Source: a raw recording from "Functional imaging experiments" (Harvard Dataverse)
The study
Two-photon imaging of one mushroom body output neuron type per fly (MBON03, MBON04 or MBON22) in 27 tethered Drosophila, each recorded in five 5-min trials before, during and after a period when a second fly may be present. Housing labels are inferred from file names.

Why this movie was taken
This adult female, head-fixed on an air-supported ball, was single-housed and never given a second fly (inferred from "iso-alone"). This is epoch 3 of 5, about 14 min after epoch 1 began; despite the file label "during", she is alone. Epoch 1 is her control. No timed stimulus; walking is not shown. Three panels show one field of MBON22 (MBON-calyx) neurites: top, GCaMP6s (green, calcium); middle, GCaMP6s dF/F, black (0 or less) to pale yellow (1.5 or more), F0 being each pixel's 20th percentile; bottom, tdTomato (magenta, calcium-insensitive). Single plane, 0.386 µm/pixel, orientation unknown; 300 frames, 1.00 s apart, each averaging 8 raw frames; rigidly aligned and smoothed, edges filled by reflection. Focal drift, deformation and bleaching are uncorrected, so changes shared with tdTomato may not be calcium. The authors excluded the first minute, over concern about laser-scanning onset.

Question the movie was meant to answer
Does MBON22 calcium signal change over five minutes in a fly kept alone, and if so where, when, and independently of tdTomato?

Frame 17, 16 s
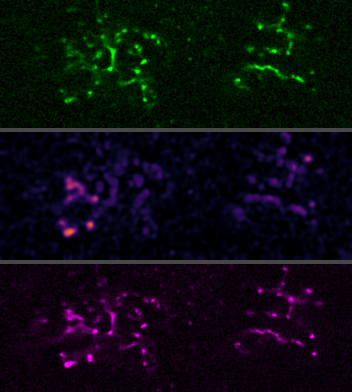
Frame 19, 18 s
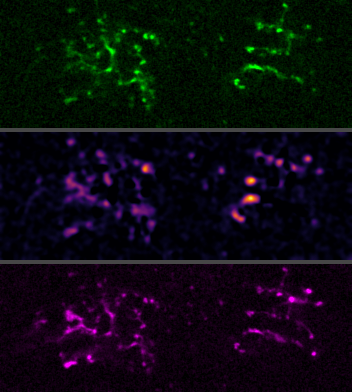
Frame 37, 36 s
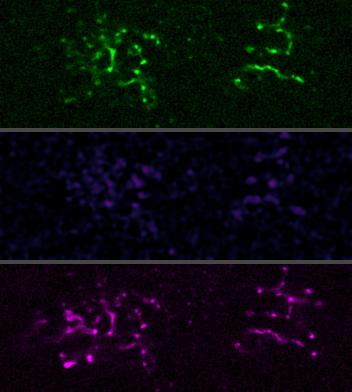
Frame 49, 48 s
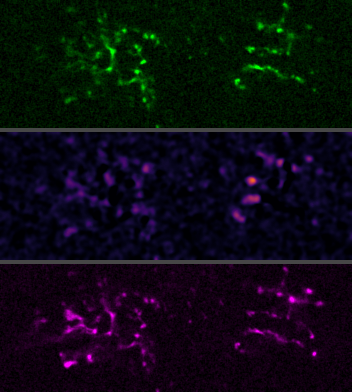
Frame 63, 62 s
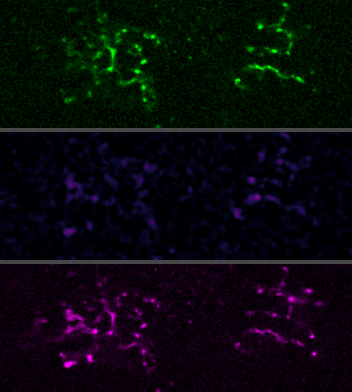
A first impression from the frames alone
Two classes of neurite with different GCaMP-to-tdTomato balance and different dynamics. Seen: the fork and swellings are among the strongest tdTomato structures yet faint in GCaMP, whereas the long bent neurite and vertical process are bright in both. Only the GCaMP-poor class shows recurrent rises; the notes found the fine neurites within about 6% relative to tdTomato at those moments. Inference: the field may contain two labelled cells or cell types, or two compartments of one neuron with different resting calcium. If the driver labels a second neuron, the fluctuating signal might not be MBON22 at all, and averaging the whole field would dilute or misassign it.

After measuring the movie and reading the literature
Two neurite sets: one fluctuates, one stays steady
In one fly, branches labelled as a single memory-centre output neuron fall into two sharply separate sets: one has a weak calcium signal that swings several-fold over tens of seconds, in step in the left and right clusters, while the neighbouring set stays bright and almost steady.

What cannot be tested comes first. The two kinds of branch could not be traced to cell bodies, the driver is not given, walking is not shown, and all five movies opened are one fly. So the reader's observation can be checked, but whether these are two neurons or two parts of one cannot be settled.

The observation holds. The GCaMP-to-tdTomato ratio of bright pixels is bimodal in five of five recordings, with 0.9-2.4% of pixels near the valley. The poor class lies on the outer side of both clusters and is 6.6-7.2-fold lower in the main movie.

The classes also move differently. In the main movie 10 of 10 poor components follow the opposite cluster's poor trace, and 0 of 29 rich components do; over five epochs, 41 of 47 and 0 of 144, the shortfall all at 1 h and 2 h. The poor ratio has an SD of 36-39%, the rich under 4%. An injected 2% modulation was recovered in the rich average, which itself showed 0.3%; single rich components reach 6.0%.

Several measurements cut the other way. Poor tdTomato is itself correlated between sides and with the ratio, so shared focus change is present. In absolute GCaMP the poor class varies only about 2.6 times as much as the rich one, and little more than it at 1 h. At 2 h the classes correlate weakly. Yet in 59 focus-stable frames left and right poor branches still correlate at 0.95, and with tdTomato regressed out at 0.94, with a map in the poor branches' own shape. The fluctuation is not distinguishable from slow noise in period.

Could processing make this? Averaging eight frames hides anything faster than about a second and smoothing blends neighbours, which would blur two classes rather than create them. Rigid alignment leaves focus change, addressed above. A single plane hides joins through depth. Contrast clipping was excluded and the result survives without gamma correction; no frames are duplicated.

Two cells or cell types seem likelier (about 55%): few intermediate ratios, a near-background gap between opposite-class tips, a step at a contact. Two compartments of one neuron remain (about 33%): published tables list one MBON-calyx cell and a driver annotated with it alone, and saturated GCaMP could hide shared activity. Averaging the whole field would mix a steady and a moving signal either way.

The record does not mention this and the paper was not found. Off-target labelling and walking-linked activity are known; the nearest paper opened names the neuron but, in the passages read, shows no such pattern.

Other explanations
(a) Two compartments of one MBON22 per side, about 33%. For: one MBON-calyx cell listed; the poor set includes long trunk-like fibres in off-plane frame 11. Against: needs a 3-7-fold ratio step with almost no intermediates and near-isolation of 30-40% swings. Near-saturated GCaMP in the rich branches could hide shared swings; not excluded. Rich GCaMP is not wholly fixed (0.183 to 0.248 after scan onset at 1 h), but focus could cause that.

(b) Focus drift or motion as the main cause, about 6%. For: poor tdTomato co-varies between sides and with the ratio. Against: r 0.95 in 59 focus-stable frames; residual r 0.94 with the poor branches' own shape; at 1 h and 2 h the ratio is nearly uncorrelated with tdTomato (-0.08 to -0.13) yet still synchronous.

(c) tdTomato bleed-through or red autofluorescence in the poor class, about 2%. Against: a fixed fraction cannot give a 3.7-fold ratio swing.

(d) Different GCaMP protein level rather than resting calcium: may contribute to the static offset in either reading and is not separable; cannot alone give the swings.

(e) Display, averaging or decoding, under 2%; see full report.

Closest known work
Nearest opened: PMC4273436 (passages; Aso 2014). Same neuron type: one MBON-calyx (MBON-22), driver MB242A annotated with it alone. The passages read contain no two-colour calcium imaging of it. Left as new: two ratio classes with separate dynamics in an MBON22-labelled field, in one fly.

PMC11759409 (passages opened): many split-GAL4 lines have off-target expression, the general kind of explanation favoured here; no MBON22 case seen.

PMC10168698 (passages opened; Aimon 2023): brain-wide activity tied to walking, and it cites mushroom-body dopaminergic neurons correlated with walking bouts. A possible source of the synchrony; the passages read show no MBON22.

PMC10225628 (abstract only): larval calyx output neurons responding to odour; different stage and stimulus.

PMC10945696 (searched for MBON22 and calyx, no match).

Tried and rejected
Focus or motion as the whole cause (tdTomato regression and contralateral maps; focus-stable frames). Bleed-through. Display gamma, saturation, duplicate frames. A hidden class-average modulation of 2% or more in the rich branches (injection). A regular rhythm: no period exceeds an AR(1) null. My first draft said the rich class follows by 1% or less; that holds for the class average only, and is now narrowed, since single components reach 6.0%. The decline over 2 h was not pursued as biology: one fly, no control for bleaching or health.

